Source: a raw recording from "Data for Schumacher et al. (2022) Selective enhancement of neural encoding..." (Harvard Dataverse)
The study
The authors image layer 2/3 of primary visual cortex in tree shrews before and after they learn a fine go/no-go orientation discrimination. Licking after 135 deg gratings is rewarded; 90 and 112.5 deg are unrewarded.

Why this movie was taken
It is one of four recordings from animal t05 (task and passive viewing, before and after learning; task sessions 30 days apart). This is the task after learning: awake, head-fixed, two-photon imaging of GCaMP6s (brighter when calcium rises). Left: fluorescence. Right: dF/F of the same field, black 0.05 to white 1.0; F0 is each pixel's 20th percentile. The excerpt, picked for its many trials, starts 630 s into a 3955 s recording: 240 frames, 0.2651 s each, 0 to 63.6 s. The animal licks to start a trial; static gratings last 0.5 s. Onsets: 5.0 (90 deg), 7.0 (135), 14.4 (112.5), 27.4 (135), 47.3 (90), 49.3 (135), 56.9 s (90). Liquid rewards: 7.6 and 49.8 s. Pixel size not recorded (paper: 1.19-1.85 µm). Frames are motion-registered, averaged in fours and smoothed, more on the right; flickering grain is photon noise, and edge lines can come from registration.

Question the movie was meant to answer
How, if at all, does activity in this field relate to the gratings and task events after training?

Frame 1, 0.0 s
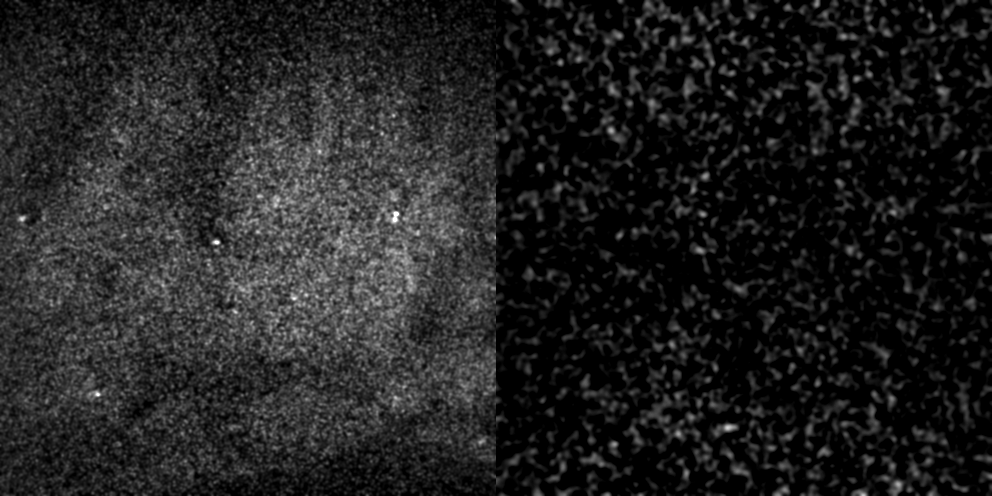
Layer 2/3 of tree shrew visual cortex is near rest here, five seconds before the first grating. Its excitatory neurons, restrained by local inhibitory cells, receive visual drive from layer 4 and from one another. In tree shrews, neurons preferring similar orientations cluster into columns, so a grating normally recruits a patchy subset of cells. Their spikes open voltage-gated calcium channels, and GCaMP6s reports the calcium entry, rising over a few hundred milliseconds and decaying over a second or more, so a response should outlast its 0.5 s grating.

The raw fluorescence is mostly a diffuse haze, probably indicator in intermingled dendrites and axons, with few distinct cell bodies; resting GCaMP6s is dim. The darker bands are probably shadows of blood vessels. The few compact bright spots have no strong dF/F counterpart, so they are steadily bright, perhaps overfilled cells or debris, rather than firing now. The dF/F shows scattered grain and one small brighter spot low in the field, which a single frame cannot separate from noise.

The trials will test whether the rewarded 135 deg grating recruits different cells from 90 and the harder 112.5 deg, and whether licking, reward or arousal also drives activity. This recording alone cannot show what learning changed.

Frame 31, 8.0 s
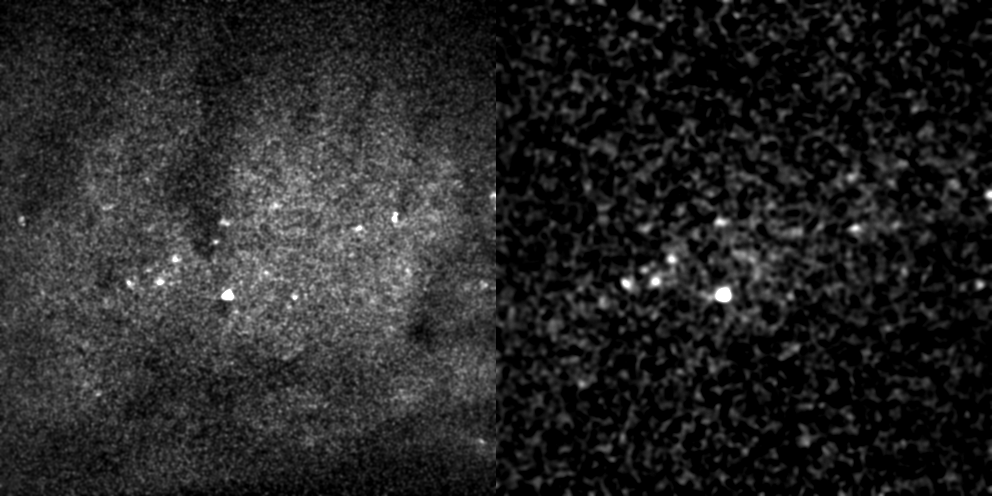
Two gratings have now driven largely different sparse sets of neurons. The field stayed quiet until the unrewarded 90 deg grating at 5.0 s; by 5.3 s three separate cells had bright dF/F and the surrounding haze had risen, probably from visually driven axons and dendrites. That speed fits a visual response through layer 4. By 6.7 s only one of the three was still clearly lit, as calcium was cleared and GCaMP6s decayed.

The 135 deg grating at 7.0 s then drives a new lead neuron, already at the top of the dF/F range by 7.2 s. Reward came only at 7.6 s, so reward cannot have started this response; visual drive fits best. By 8.0 s several smaller cells near it and a few farther across the field have joined, with raised haze around the brightest. One of the 90 deg cells is active again; the other two are not. The clustering fits neurons sharing an orientation preference. The followers brighten between about 7.5 and 8.0 s, around offset and reward, so licking, reward or arousal could contribute to them, and one trial of each grating cannot establish tuning. The low spot at 0.0 s did not persist, so it was probably noise.

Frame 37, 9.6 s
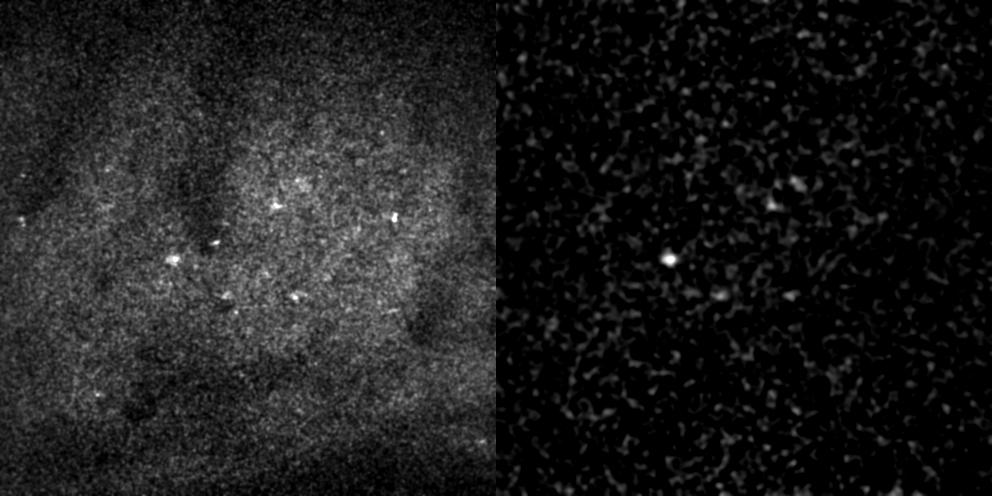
The population response to the 135 deg trial is breaking up, and its cells follow different time courses. The brightest cell and its small neighbours fade from 8.0 s to about 9.0 s along with the surrounding haze, as expected if spiking fell soon after the grating ended and calcium was pumped out while GCaMP6s released it.

Other neurons do not fit one shared visual burst. One cell in the cluster brightens until about 8.5 s and is still strong at 9.6 s, long after its neighbours faded, so it probably kept firing. Another, on the far side of the brightest cell, appears only at 8.2 s, peaks near 8.5 to 9.0 s and then fades. A faint pair farther away emerges around 9.3 s, over two seconds after grating onset.

The 90 deg cells were bright within 0.3 s, so these late rises suggest something besides grating onset: licking, reward consumption, arousal, a grating-offset response or spontaneous firing. One trial cannot separate these.

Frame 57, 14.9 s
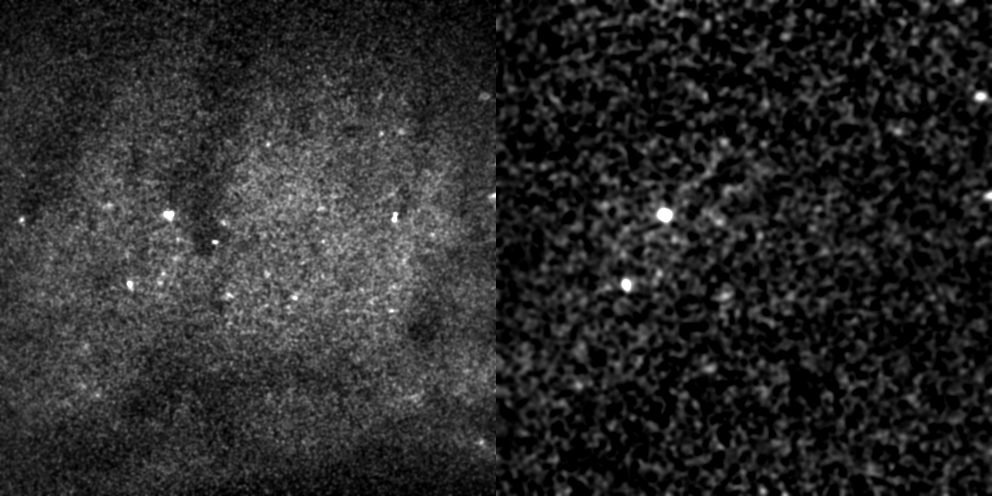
The network fires again without a grating, falls silent, then responds to the unrewarded 112.5 deg grating chiefly with neurons that had answered 90 deg. The persistent cell in the 135 deg cluster dims by 10.4 s but is brilliant again at 11.4 s, so it fires in separate bouts. The late pair lights up in turn, one cell by 10.6 s and the other with the persistent cell at 11.4 s, when two more distant neurons join, over four seconds after the last grating began. Licking, arousal, eye movements or spontaneous recurrent activity could drive this shared event. Most of it is gone by 12.2 s and the field is quiet at 13.0 and 14.1 s, as calcium clears.

At 14.9 s, half a second after 112.5 deg onset, two strongly active cells appear, with two more at the edge of the field. The two strong cells lie exactly where two of the three 90 deg responders did at 5.3 s, whereas the neuron that led the 135 deg response is only weakly active. Broad orientation tuning centred nearer 90 deg would explain this overlap. dF/F also rises broadly, probably through calcium entry in dendrites and axons. The timing fits visual drive, but one trial cannot establish tuning.

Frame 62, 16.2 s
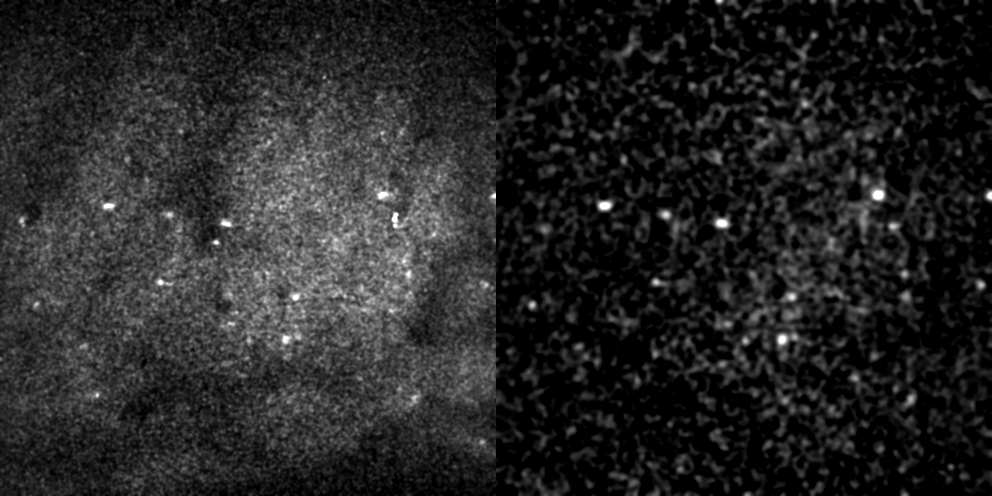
Activity passes from the first 112.5 deg responders to other neurons, although no grating is on the screen and no reward is delivered. The brightest early cell holds until 15.2 s, then fades to a faint spot by 16.2 s, and the second early cell disappears by 16.0 s. This decay fits falling spiking and calcium clearance after the grating ended near 14.9 s.

Meanwhile other neurons join in turn. Small cells near the first responder appear from 15.2 s; some fade again, but one strengthens to 16.2 s. Another cell emerges at 15.4 s and keeps brightening, and two more turn on across the field at 16.0 and 16.2 s. The dF/F haze also shifts toward that far side, so local dendrites and axons are probably active there too.

Reward cannot explain these late rises. A grating-offset response, recurrent excitation, eye movement, licking or arousal could, and one trial does not show a travelling wave.

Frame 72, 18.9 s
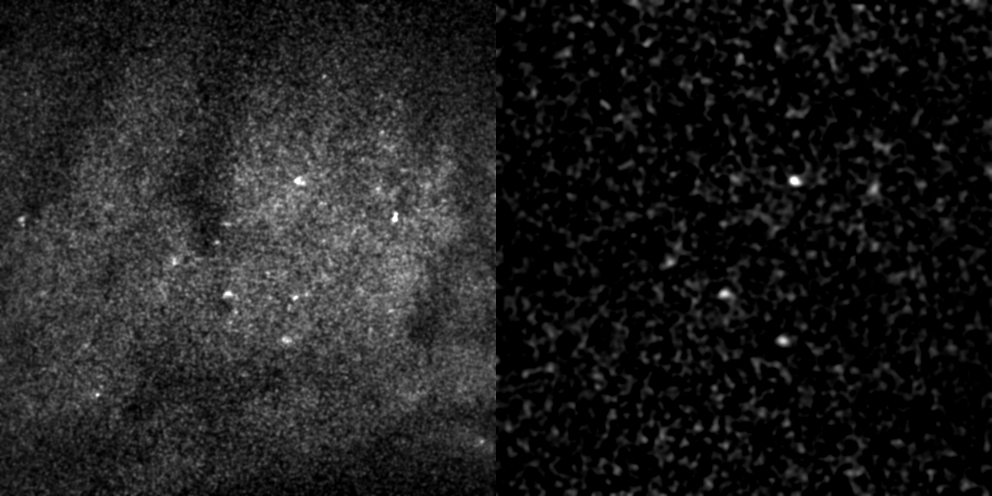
The network keeps firing without a grating or reward, in overlapping bouts by different neurons, and then quiets. Activity first grows: by 16.8 to 17.0 s two neurons low in the field have brightened, with small neighbours and raised haze around them, and the second of the early 112.5 deg responders, dark since 16.0 s, fires again. An adjoining signal, perhaps a second cell, joins the bright far-side neuron.

The bouts end separately. Several cells are gone or nearly gone by 18.1 s, while the far-side neuron and the lowest bright cell stay strong through 18.4 s, probably through renewed spiking. At 18.1 s the neuron that led the 135 deg response at 7.2 s becomes strongly active, over three seconds after a 112.5 deg grating. By 18.9 s one of the cells from the 11.4 s bout has lit up as the others dim.

The far-side cell falls over nearly a second, halving in about half a second once the decline is under way, which ordinary calcium clearance can explain; a slight focus shift at 18.1 to 18.6 s may add a little. The sequence, lasting over four seconds after 112.5 deg onset, outlasts a simple onset response and reuses cells from earlier events, so recurrent excitation is plausible; licking, eye movement or arousal remain possible.

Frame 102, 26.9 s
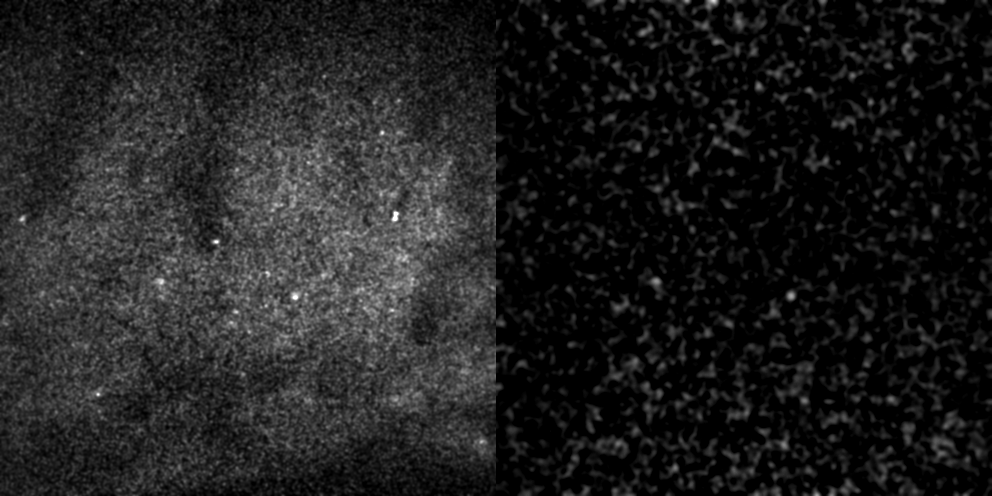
The spontaneous firing ends in one compact, synchronous burst, and then the network is nearly silent until about a second before the next trial. At 20.2 s, 5.8 s after the last grating began, at least four neurons are strongly active. Most of them lie with raised dF/F haze in a band across one side of the field, while the brightest cells of 18.9 s have faded. The haze probably reflects local axons and dendrites firing together. Its confinement suggests shared input or recurrent excitation among neighbours, perhaps triggered by an eye movement, rather than a field-wide arousal signal.

By 21.6 s the burst is gone. Steady spots dim for about half a second around 21 s, so a brief focus shift, perhaps from body movement, hastened the apparent loss; they soon recover while the burst cells stay dark, so spiking had really stopped. Apart from brief firing by two or three scattered cells between about 21.8 and 23.7 s, the cells stay quiet through 25.5 s.

Two cells then become active together, one of them a member of the 20.2 s burst; they peak near 26.3 s and are still modestly raised at 26.9 s. The 135 deg grating is still 0.5 s away, so it cannot have driven them; trial-starting licks, anticipation or spontaneous spiking could.

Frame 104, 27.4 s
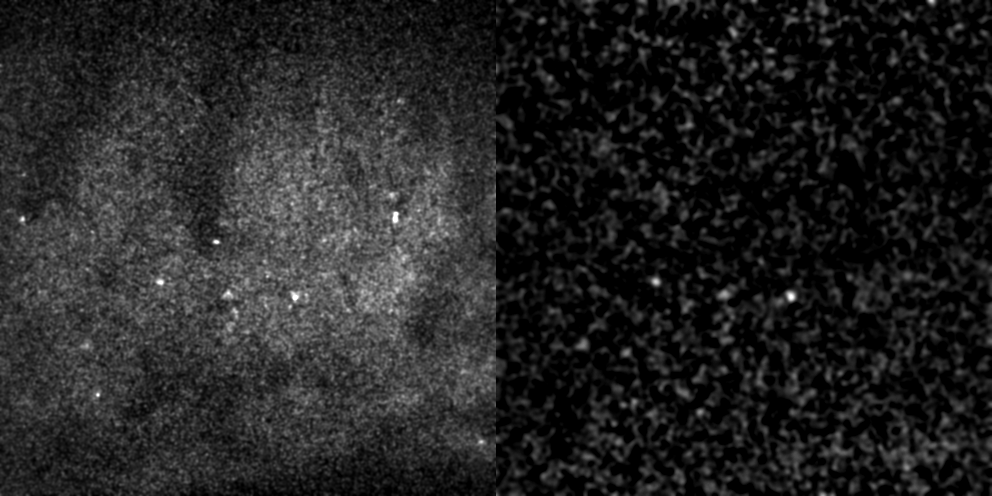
A small group of neurons strengthens its firing as the 135 deg grating arrives, but the grating did not start it. The brighter of the two cells seen at 26.9 s climbs again through 27.1 s to a strong dF/F signal at 27.4 s. The second barely changes until 27.1 s, then brightens, and raw fluorescence rises at both cells. A renewed rise over half a second suggests repeated spikes adding calcium faster than it is cleared.

A weaker signal appears between them at 27.4 s, matched by new raw brightness there, and one or two fainter spots lie lower in the field, closer to noise. The middle signal comes from the neuron that led the first 135 deg response at 7.2 s. Visual drive needs tens of milliseconds to reach layer 2/3 and GCaMP6s then lags, but this averaged frame includes the first moments of the grating and blends slightly into its neighbours. The middle signal, and part of the last rise in its flankers, may therefore be the start of the visual response. Because the animal licks to start trials, movement, arousal or anticipation could drive the flankers' earlier rise, as could spontaneous spiking. That earlier activity must be discounted when judging the coming 135 deg response.

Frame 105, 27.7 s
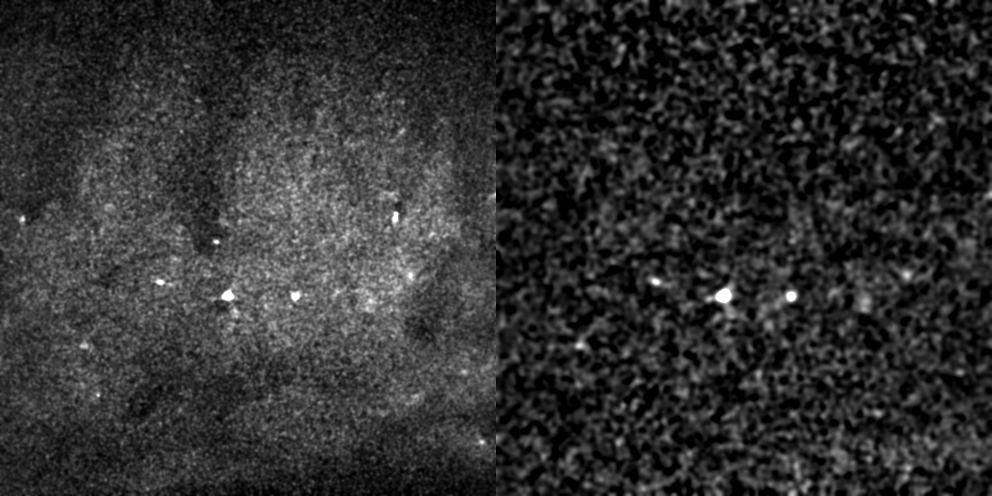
The second 135 deg grating drives the same lead neuron as the first, on top of the flankers' earlier firing. The middle neuron, weakly active at 27.4 s, reaches the top of the dF/F range within one frame, about 0.3 s after onset, and brightens strongly in raw fluorescence. It occupies the same place as the cell that led the 135 deg response at 7.2 s, and short extensions from its body brighten in the same pattern, probably the same proximal dendrites. So steep a rise suggests a burst of closely spaced spikes. It was silent until the frame that includes grating onset, so visual drive is a better explanation than amplified pre-trial firing.

The two flanking cells gain more modestly, so earlier activity still contributes to their signals. A cell farther across the field appears faintly, and dF/F haze rises broadly, more than on the earlier trials, probably from visually driven axons and dendrites. One low spot I called close to noise persists and brightens with a raw counterpart, so it is probably a cell.

No reward accompanies this rise, so reward is not needed for the lead neuron's response, but licking or arousal could still add to it.

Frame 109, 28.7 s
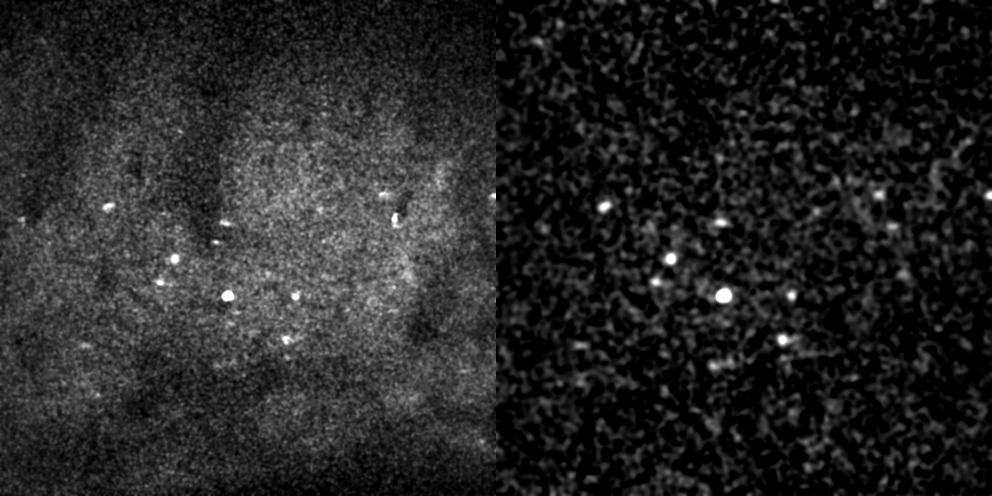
The 135 deg response spreads to more neurons after the grating ends near 27.9 s, while the first responders begin to diverge. dF/F haze is still broadly raised at 27.9 s and then subsides, as expected if shared visual drive to axons and dendrites falls away. The middle neuron nevertheless stays at the top of the dF/F range through 28.7 s; slow GCaMP6s decay could account for this without new spikes, since the display ceiling hides the first part of any fall. Its flanking cells begin to dim.

Other cells join in sequence. One far-side neuron emerges at 27.9 s, is strong by 28.2 s and fades by 28.7 s. A lower neuron is strong by 28.2 s. These are the two cells that stayed lit longest, together, in the relay after the 112.5 deg grating, so the late firing reuses a set of neurons across orientations. Two more on the opposite side keep brightening to 28.7 s, so they probably fire after offset.

No reward is recorded on this trial, so reward cannot explain these late rises. A missing rewarded lick is also likely, which weakens licking as the cause, though lick times are not shown. Offset responses or recurrent excitation are plausible; eye movement or arousal remains possible.

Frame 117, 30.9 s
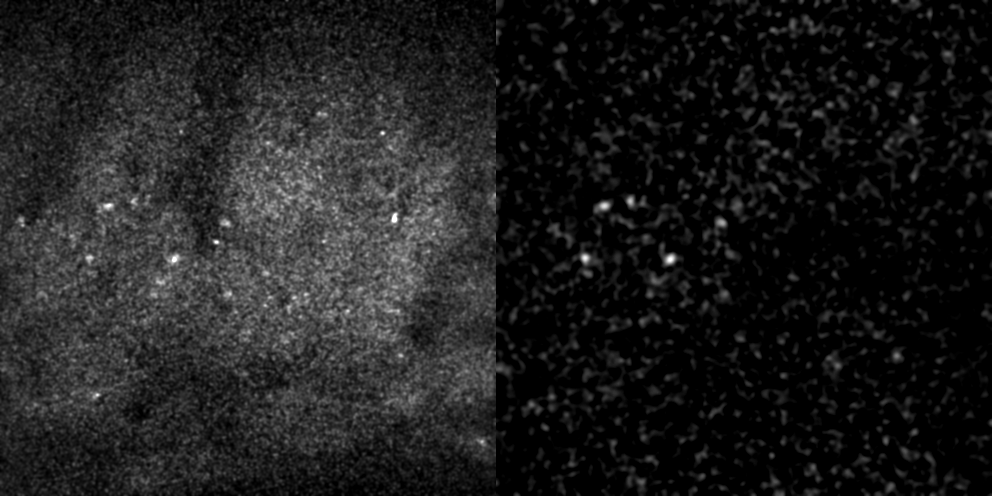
The 135 deg response runs down, while a smaller group of neurons keeps firing with no grating on the screen. The middle neuron shrinks steadily from 29.0 s, is faint by 30.1 s and has almost gone by 30.6 s, a smooth decay that supports my earlier reading of calcium clearance and GCaMP6s unbinding without much new spiking. The lower late responder fades over the same period.

Other cells clearly fire again. One neuron in the nearby cluster dims by 29.8 s, then rebounds at 30.1 s and stays strong to 30.9 s. The far-side neuron that fired at 28.2 s, lost in the background at 29.0 s, is bright again from 29.5 to 30.1 s and gone by 30.6 s. A neuron from the opposite side, which had joined the 112.5 deg relay too, holds near the top of the range to 30.3 s. Two new neurons appear on the side that is still active by 30.9 s.

The dF/F haze drops across the opposite side by 30.6 s, probably as dendrites and axons there quieten; the stationary tissue texture does not change, so focus movement is an unlikely cause. Firing over three seconds after onset fits recurrent or state-driven activity better than direct visual drive.

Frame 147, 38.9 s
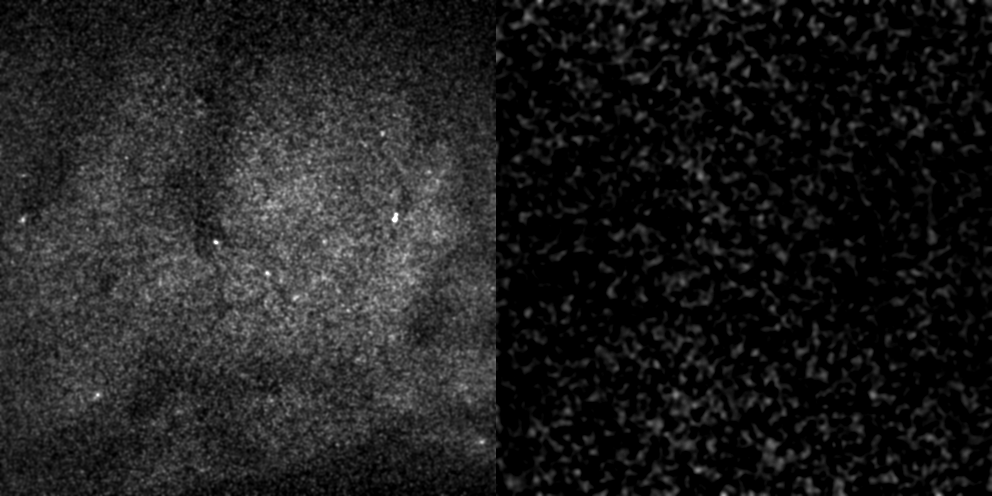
The tail of the 135 deg response ends, and the network settles into a mostly silent state broken by brief, sparse firing. The five clearest cells still active at 30.9 s are back at baseline by 32.2 s, so their spiking probably stopped and calcium was cleared. Steadily bright spots stay in view, making focus loss an unlikely cause.

One of those cells, beside the vessel shadow, fires again at 33.5 s and 36.2 s and is silent at 34.9 s. A distant neuron across the field and a third cell between them brighten with it both times, while another partner joins only the first. The same three were active together at 11.4 s. Through this quiet stretch their calcium rises and falls almost in parallel, so shared input or distributed recurrent excitation binding them into one ensemble is more likely than chance. One further cell, active before the 27.4 s trial, fires near 37.3 s, and none stands out at 38.9 s.

No grating or reward occurs here, so these bouts are spontaneous or linked to licking, eye movements or arousal. Such ongoing firing could mimic a late trial response, weakening any link between the earlier late rises and task events.

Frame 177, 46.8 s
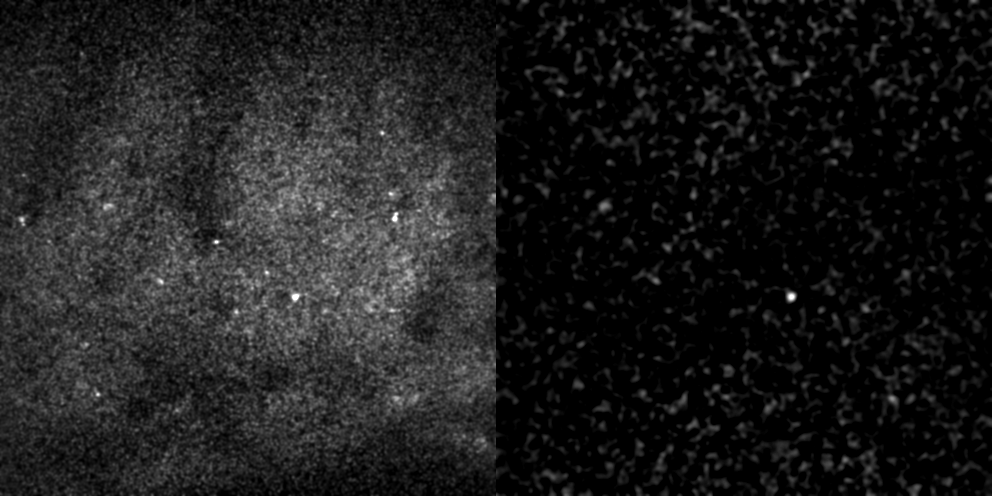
The network stays mostly silent between trials, broken by two brief bouts of firing in different cells that have each fired together before. At 40.2 s the distant neuron and the middle cell of the trio seen at 33.5 and 36.2 s fire again, with the cell beside the vessel shadow weaker, all brightening in raw fluorescence too. Repeated firing far from any trial marks them as a spontaneous ensemble. By 41.5 s they have faded, while a signal beside the distant cell appears, probably a neighbour active in its turn. At 42.8 and 44.2 s no cell stands out.

A second group is active at 45.5 s, 1.8 s before the next grating: two distinct neurons and a fainter third. By 46.8 s one of the two has almost gone, while the other stays near the top of the dF/F range. Because its partner's calcium signal decayed over the same 1.3 s, this cell probably kept spiking.

These two are the same pair that fired about a second before the 27.4 s trial. Anticipation, trial-starting licks or arousal could therefore drive them, but one also fired near 37.3 s, ten seconds before any grating, so spontaneous firing remains plausible. The persistent cell's signal must be discounted when judging the coming 90 deg response.

